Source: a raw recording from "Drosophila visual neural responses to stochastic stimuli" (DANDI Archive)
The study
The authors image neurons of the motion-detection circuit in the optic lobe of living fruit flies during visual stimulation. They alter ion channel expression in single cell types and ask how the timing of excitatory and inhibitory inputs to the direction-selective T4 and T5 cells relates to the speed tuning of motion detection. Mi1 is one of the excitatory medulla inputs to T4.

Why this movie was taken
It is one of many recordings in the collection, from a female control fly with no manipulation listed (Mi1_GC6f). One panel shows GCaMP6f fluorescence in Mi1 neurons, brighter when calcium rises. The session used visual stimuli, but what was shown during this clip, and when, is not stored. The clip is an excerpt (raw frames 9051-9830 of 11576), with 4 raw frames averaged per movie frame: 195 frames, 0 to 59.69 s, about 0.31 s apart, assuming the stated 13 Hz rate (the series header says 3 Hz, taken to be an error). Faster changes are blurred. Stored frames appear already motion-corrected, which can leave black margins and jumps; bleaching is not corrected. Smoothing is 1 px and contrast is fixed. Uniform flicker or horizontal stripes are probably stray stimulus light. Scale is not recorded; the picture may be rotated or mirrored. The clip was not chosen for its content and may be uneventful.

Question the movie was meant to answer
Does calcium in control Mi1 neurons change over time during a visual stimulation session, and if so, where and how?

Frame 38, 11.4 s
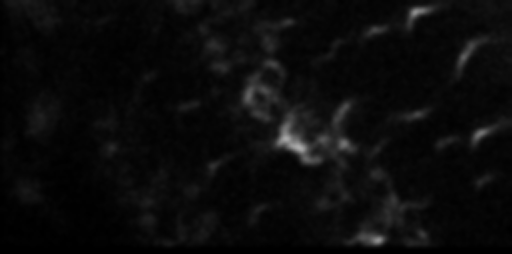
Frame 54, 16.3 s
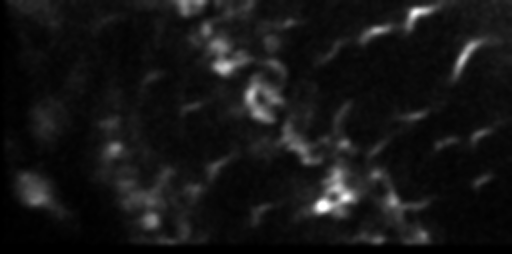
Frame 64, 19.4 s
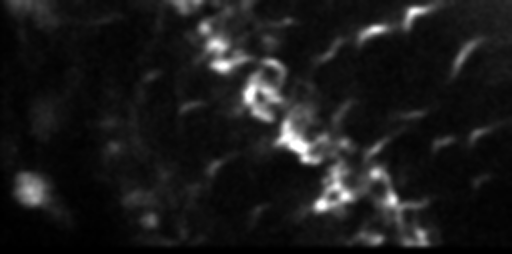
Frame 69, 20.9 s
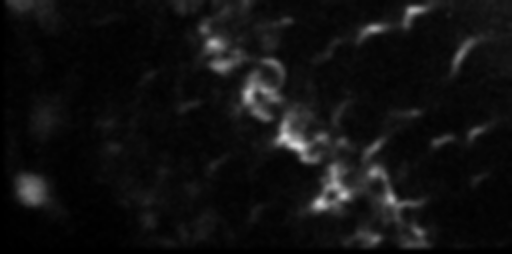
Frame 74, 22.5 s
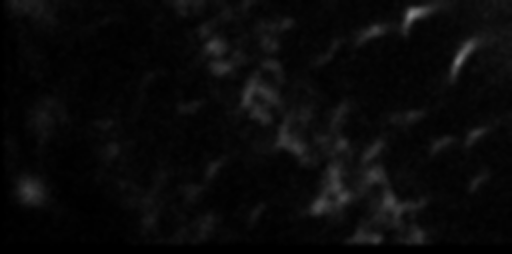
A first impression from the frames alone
The near-end column breaks the apparent 40 s repeat. Seen: the ring, the linking arbor and the cluster beyond it look similar 40 s apart (0-1.5 with 40.9-42.5 s, 8-10 with 48-50 s, 18-20 with 58-60 s). The near-end column does not: it is dim at 8.3-10.2 s but strong at 49.2-51.1 s, and strong at 19.4-20.3 s but dim at 57.8-59.7 s. Inference: the stimulus may not be a simple four-epoch loop. Part of it may be random between repeats, or this column may adapt or shift with depth. It weakens the notes' 40 s proposal while leaving the 10 s rhythm intact.

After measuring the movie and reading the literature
Neighbouring Mi1 columns skip different 10-second cycles
In one fly, two of five neighbouring Mi1 arbors stayed dim in some 10-second cycles while the others brightened, each in different cycles, but the cause, a changing visual stimulus or a change inside the cells, cannot be told without the stimulus log.

What could not be done comes first: there is no stimulus log, only 780 of 11576 raw frames, and the source paper could not be opened. The cause is therefore untested.

Mi1 neurons sit one per column, so each arbor in the row should report light at one small patch of the visual field. The question was whether the near-end column departs from a 40 s repeat kept by the rest.

The departure is real in this fly. The near-end arbor is 3.2 times brighter at 49-51 s than at 8-10 s and 2.3 times dimmer at 58-60 s than at 18-20 s, while the ring, linking arbor and next cluster change by under 10%. Registration does not change it and its fine structure remains when dim, so it has not left the focal plane. Its resting level is steady and its strong cycles come irregularly, which fits neither bleaching nor adaptation.

The premise is weak. A 10 s rhythm is clear here and in four of five other flies. A 40 s period is not: the clip holds one and a half, the ring correlates equally at 10 to 40 s, and only one cluster and a cell body sharing its trace stand out when cycle order is shuffled (p=0.022, uncorrected). Two of five arbors, not one, skip cycles, and they skip different ones. With a strict test after registration, comparable skipping appears in two of four other rhythmic movies, one of them the NaChBac fly; a looser count of three was withdrawn.

The likeliest account is a 10 s on-off schedule whose content over each column changes between cycles, supported by start times that differ between arbors within one cycle. Evidence against it came from a later test: fast fluctuations are shared between arbors, and the near-end arbor follows the ring's even in its dim cycles. Part of this may be scatter, movement or laser noise, since it also occurs in quiet periods. But it leaves room for shared light with a private change of gain in single cells, as might occur under the full-field flicker used in a related Mi1 study. I put these at about 55% and 25%.

The first reader was right that the 10 s rhythm stands and that a simple four-epoch loop is doubtful, and wrong to treat the near-end column as the lone exception to a sound 40 s repeat. Columns with different receptive fields answering different noise-bar content would be ordinary. Left as new is only the description in one fly.

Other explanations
1. Private gating, excitability or slow network modulation of single columns under largely shared input: about 25%, raised. For: shared fast fluctuations with cycle-dependent slope (D 0.24 dim, 1.00 bright; soma 0.11, 1.44; E 0.52, 0.87); full-field stochastic light was used for Mi1 at ~13 Hz in PMC6823504. Against: slopes partly follow brightness by construction; scatter and movement not removed; start times differ between arbors.
2. True 40 s loop with E the exception: about 10%. For: D and soma repeat closely. Against: p=0.022 uncorrected, one cell, other arbors not distinctive.
3. A 30 s loop for E: r 0.79 but p=0.20; two strong cycles suffice. About 5%.
4. Adaptation or bleaching: <3%; order is weak, weak, strong, weak, weak, strong, weak, with steady troughs.
5. Depth shift, lateral shift or frame edge: <3% for E. F lies near the moving lower margin and is not relied on.

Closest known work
PMC6823504 (opened by passages), nearest: Mi1 arbors, separate ROIs for different cells, ~13 Hz, ~10 min full-field stochastic light. Differs: voltage and glutamate reporters; no 10 s cycles or skipped cycles in the passages read.
PMC13211874 (opened by passages): Mi1 GCaMP6f, receptive fields from 12 independent 5 degree noise bars, so neighbouring columns can receive different input. Differs: no cycle-by-cycle comparison in the passages read.
PMC8371135 (opened by passages): noise bars and shuffled stimulus order for T5 inputs; OFF pathway.
PMC9474608, source: not readable.
Left as new: only the description, in one fly, of two neighbouring arbors skipping different cycles.

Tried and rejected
Could not be run: comparison with the stimulus log, and autocorrelation over all 11576 raw frames (780 available). Shift, saturation, bleaching and duplicates were rejected as causes. A 30 s period for E: p=0.20. Looser count of skipped cycles replaced by; the strict test misses D. The image-based numbers of a check used an overwritten file and were redone in a check. Split-half values in a check are not evidence, as adjacent smoothed pixels are not independent. The 10 s phase relative to recording start differs between flies, so movies could not be aligned.
Processing: averaging 4 raw frames and 1 px smoothing blur fast changes and can raise shared fast correlations, but cannot make a 5 s, threefold change in one arbor. The excerpt is what makes 40 s look convincing: it holds 1.5 such periods. A single optical section mixes cells, so arbor is not strictly cell.

